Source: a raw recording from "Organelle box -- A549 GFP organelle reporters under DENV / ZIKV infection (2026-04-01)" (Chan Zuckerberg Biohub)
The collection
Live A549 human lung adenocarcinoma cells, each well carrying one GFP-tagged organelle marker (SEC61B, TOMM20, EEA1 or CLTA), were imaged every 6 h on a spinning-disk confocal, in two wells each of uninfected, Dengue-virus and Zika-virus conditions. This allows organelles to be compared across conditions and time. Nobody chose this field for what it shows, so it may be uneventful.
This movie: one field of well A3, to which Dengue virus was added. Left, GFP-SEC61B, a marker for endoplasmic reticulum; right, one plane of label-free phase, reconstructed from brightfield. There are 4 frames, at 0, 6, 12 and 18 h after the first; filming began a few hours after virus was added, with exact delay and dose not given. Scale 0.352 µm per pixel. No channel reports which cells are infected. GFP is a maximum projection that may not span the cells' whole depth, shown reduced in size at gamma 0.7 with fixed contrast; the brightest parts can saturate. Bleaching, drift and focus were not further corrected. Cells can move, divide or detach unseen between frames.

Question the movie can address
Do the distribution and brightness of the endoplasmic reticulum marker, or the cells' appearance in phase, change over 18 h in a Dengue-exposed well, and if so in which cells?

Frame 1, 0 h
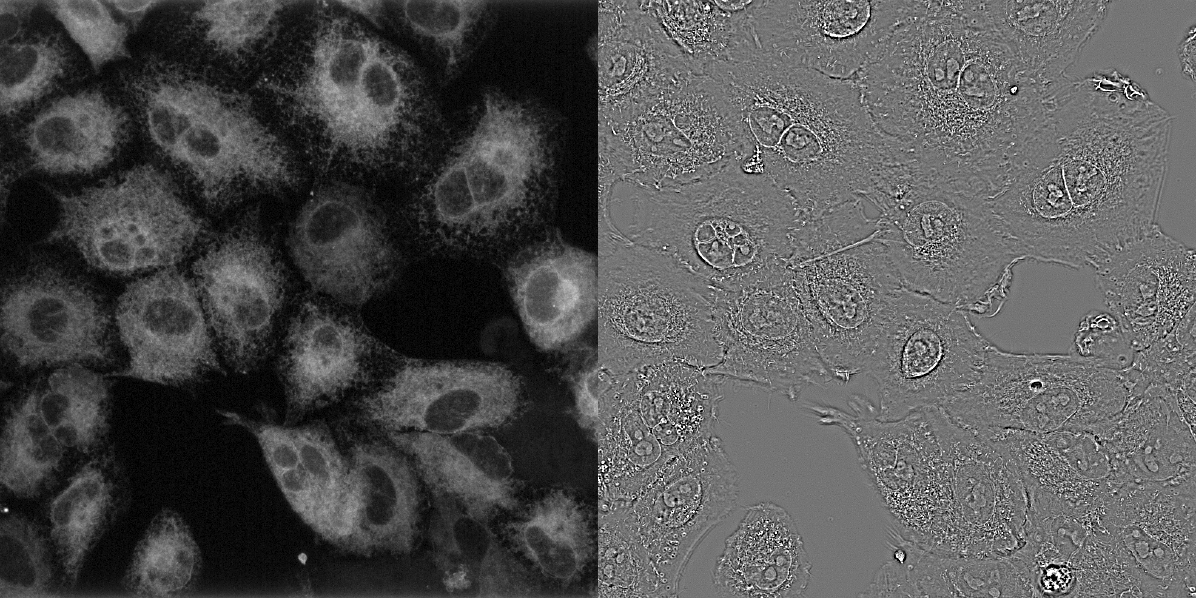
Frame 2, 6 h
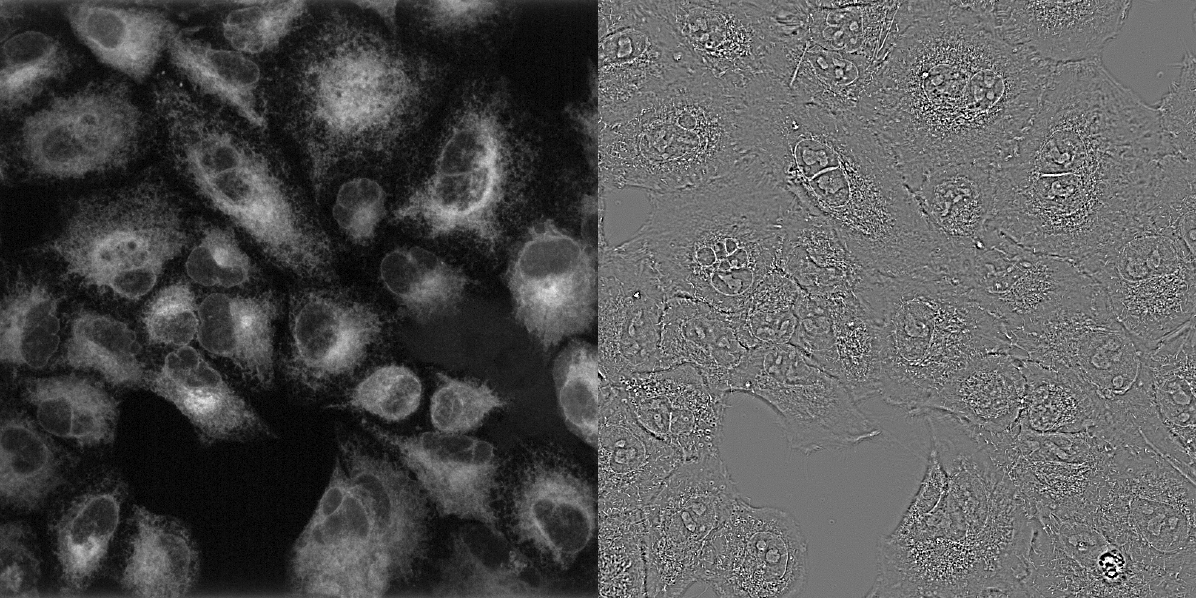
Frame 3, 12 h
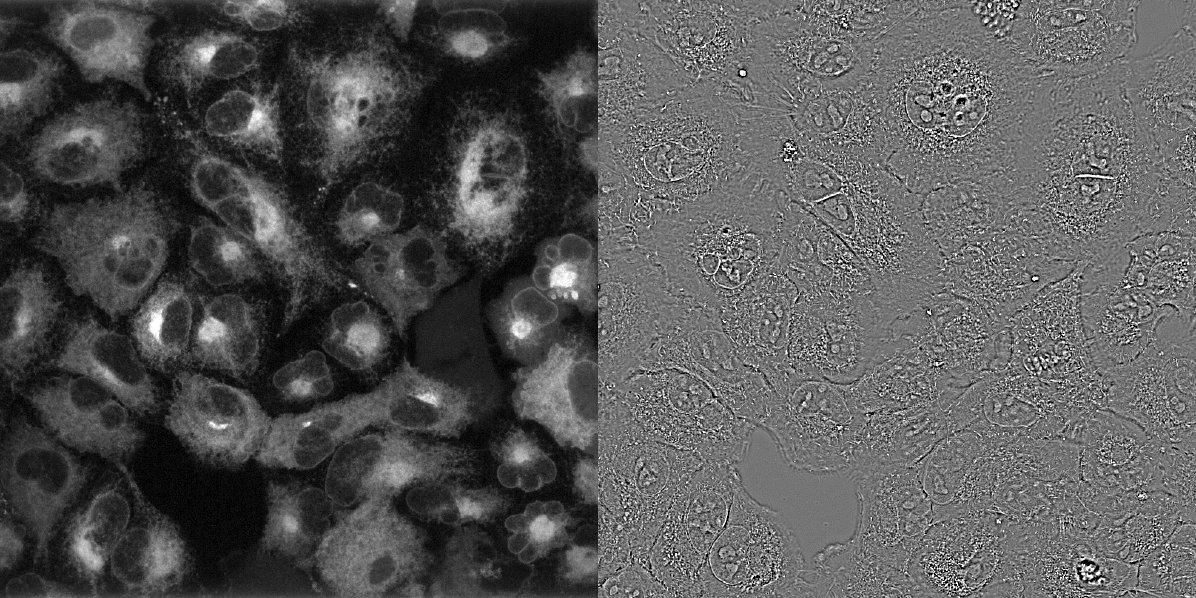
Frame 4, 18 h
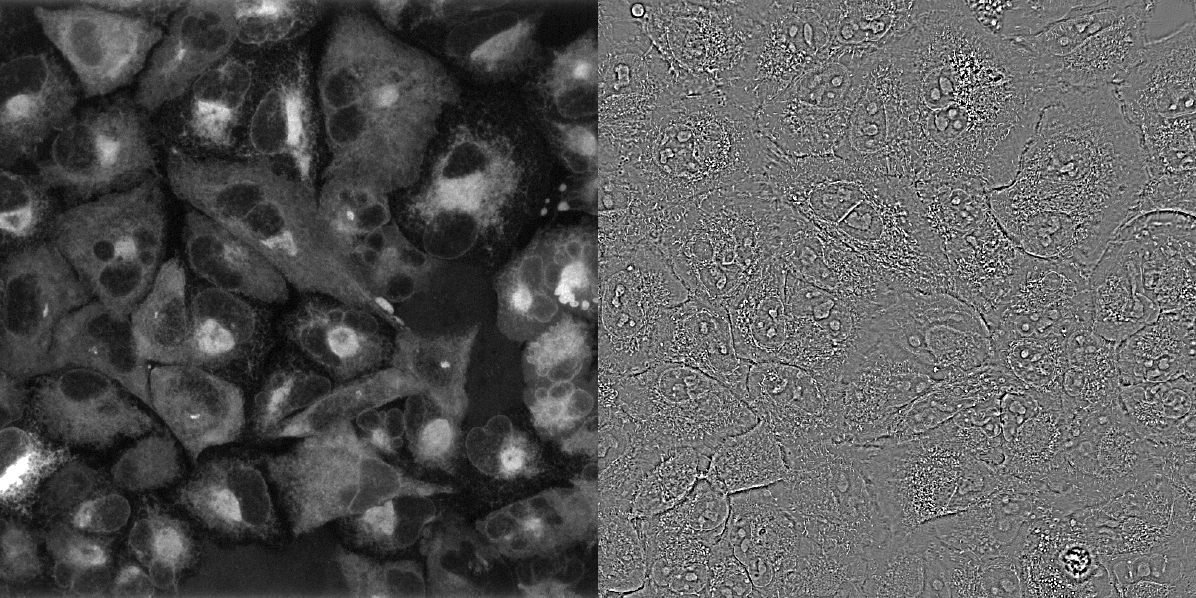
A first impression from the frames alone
A second ER state: smooth, lace-poor cytoplasm with usually one intense SEC61B streak or spot. These cells do not carry a broad mass. Their ER signal becomes fine and even out to the edge, with one short streak or small spot near the nucleus. Adjacent cells keep lace, so the change is cell by cell. The central and upper-centre cells were lacy earlier, so this is a conversion. It could be ER broken into elements too small to resolve, ER sheets replacing tubules, marker displaced from normal ER, or a stage after or instead of the compact mass. Smooth ER also occurs in some uninfected cells; the pairing with one intense focus is the feature to test.

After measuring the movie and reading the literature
Some dequeued-to-smooth ER cells in Dengue wells
In one dengue-exposed field, 5 of 12 cells followed from 12 to 18 h lost much of a bright patch of endoplasmic reticulum marker beside the nucleus and turned from lacy to smooth, but in most cells followed across three fields the patch stayed or grew.

Tests the claim needs but cannot have here: an infection label, a second ER marker, z-stacks and short intervals. One that could be run, following more cells, narrowed it.

The reader's observation stands. The elongated central and upper-centre cells are lacy at 0-12 h and smooth out to a sharp edge at 18 h. At matched brightness, lace falls from 0.157 to 0.091 and from 0.161 to 0.079 between 12 and 18 h, and the drop survives moving the region. A large neighbour stays lacy (0.156) and one followed uninfected cell is flat. The multinucleate cell changes less and earlier.

The reader said these cells carry no broad mass. At 12 h the two clear converters did carry a bright zone; its share of the signal then fell from 0.30 to 0.07 and from 0.34 to 0.05. This suggested that smoothness follows a mass. A wider follow-up limits that idea: 5 of 12 cells in the main field smoothed and lost at least half their bright area, but 0 of 7 and 0 of 3 did so in two other Dengue fields. Bright zones held or grew in 13 of 22 cells, and one smooth cell had no earlier mass. So conversion is a minority event seen in one field, and no general order is claimed.

Smoothness alone is ordinary in uninfected cells. Smooth patches with a strong focus rise from 2 to 15, 0 to 8 and 2 to 8 over 18 h in three Dengue fields of two wells, against 0 to 0 and 2 to 4 in two uninfected fields. Patches are not cells, and thresholds were set after viewing. Zika counts are 0-1, yet a few such cells are visible by eye, so Dengue specificity is not claimed.

The nature of the smooth signal is unknown. Dark nuclei argue against free GFP; a GFP-poor patch is too dim for autofluorescence to supply most of it. The maximum projection could produce a smooth look if a cell thickened or moved in height; the sharp remnants and lacy neighbour argue against field-wide defocus, not against that.

The record has no paper. The nearest paper opened, PMC10754076, describes ER concentrating into a perinuclear compartment as the mature stage; PMC7708840 and PMC9640912 also describe increased central ER. Passages read do not describe a smooth state with a residual focus.

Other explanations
1. Ordinary smooth or dim cells. Smooth cytoplasm occurs without virus (lace 0.060-0.075 in one uninfected cell). Those lack a strong focus and were smooth throughout; does not explain the followed conversions. About 0.15.
2. Maximum projection or cell-specific height/focus. Could smooth a thicker cell by stacking layers, or miss part of the mass. Residual masses and nuclei look crisp, a neighbour stays lacy, and phase contrast rises in every movie, which argues against field-wide defocus but not against a cell-specific change. About 0.2; not testable without the stack. The 5 conversions being all in one field, at one frame, is compatible with this rival.
3. Soluble GFP from cleavage. Nuclei stay dark; free GFP should enter nuclei (established knowledge). Larger or tethered fragments remain possible. About 0.1.
4. Autofluorescence unmasked. GFP-poor patch about 52 at 18 h against 112-212 in smooth regions of these cells apart from one brighter cell. Cannot supply most of the signal. About 0.05.
5. Bleaching or saturation. Saturation can hide mass size at 12 h, but not create texture loss at matched brightness. Bleaching should not spare a neighbour.
6. Wrong cell match over 6 h. Low for the two large cells with recognisable nuclei; real for the small cells M6 and M10.
7. Death: nuclei and septum of the elongated cell intact in phase.

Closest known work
Nearest, passages opened: PMC10754076. Flavivirus concentrates about half the ER into perinuclear main replication compartments by growth, merging and convergence of clusters, seen live with Zika. Same: bright perinuclear ER. Differs: the central compartment is treated as the mature stage; passages read mention no later dispersal or smooth state.
PMC7708840 (passages opened): Zika, U87 cells, Sec61beta-GFP, fixed 48 h; dense central tubular matrix overlapping dsRNA. No time course.
PMC9640912 (passages opened): live Dengue reporter; perinuclear ER signal rises with infection.
PMC11938384 (passages opened): A549, a peptide-lipid complex causes peripheral ER loss and vesiculation in minutes in dying cells; not viral.
PMC5915449 and PMC8041242: abstracts only.
Left as new: smooth marker plus residual focus, and loss of the bright zone in a minority of cells. Absence is from an open-access search and selected passages only.

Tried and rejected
Measurements against or uninformative: whole-field texture gave only a weak shift in the main movie and no clean separation by condition. Small hand-placed spots: confounded by position and intensity. First focus detector: did not separate conditions; uninfected2_3 reached 14. Nuclear-rim profile: did not separate smooth from normal cells; only the multinucleate cell clearly lost its rim, so rim loss is not claimed. Multinucleate cell: no smoothing from 12 to 18 h and bright share rose. Wider follow-up: 0 of 10 conversions outside the main field, 13 of 22 bright zones held or grew. The Zika cell at (460,200) gained lace by 18 h (0.126 to 0.147). Patch thresholds in a check and criteria in a check were set after seeing data; cells were chosen and matched by eye, not blind; discs include some neighbours.

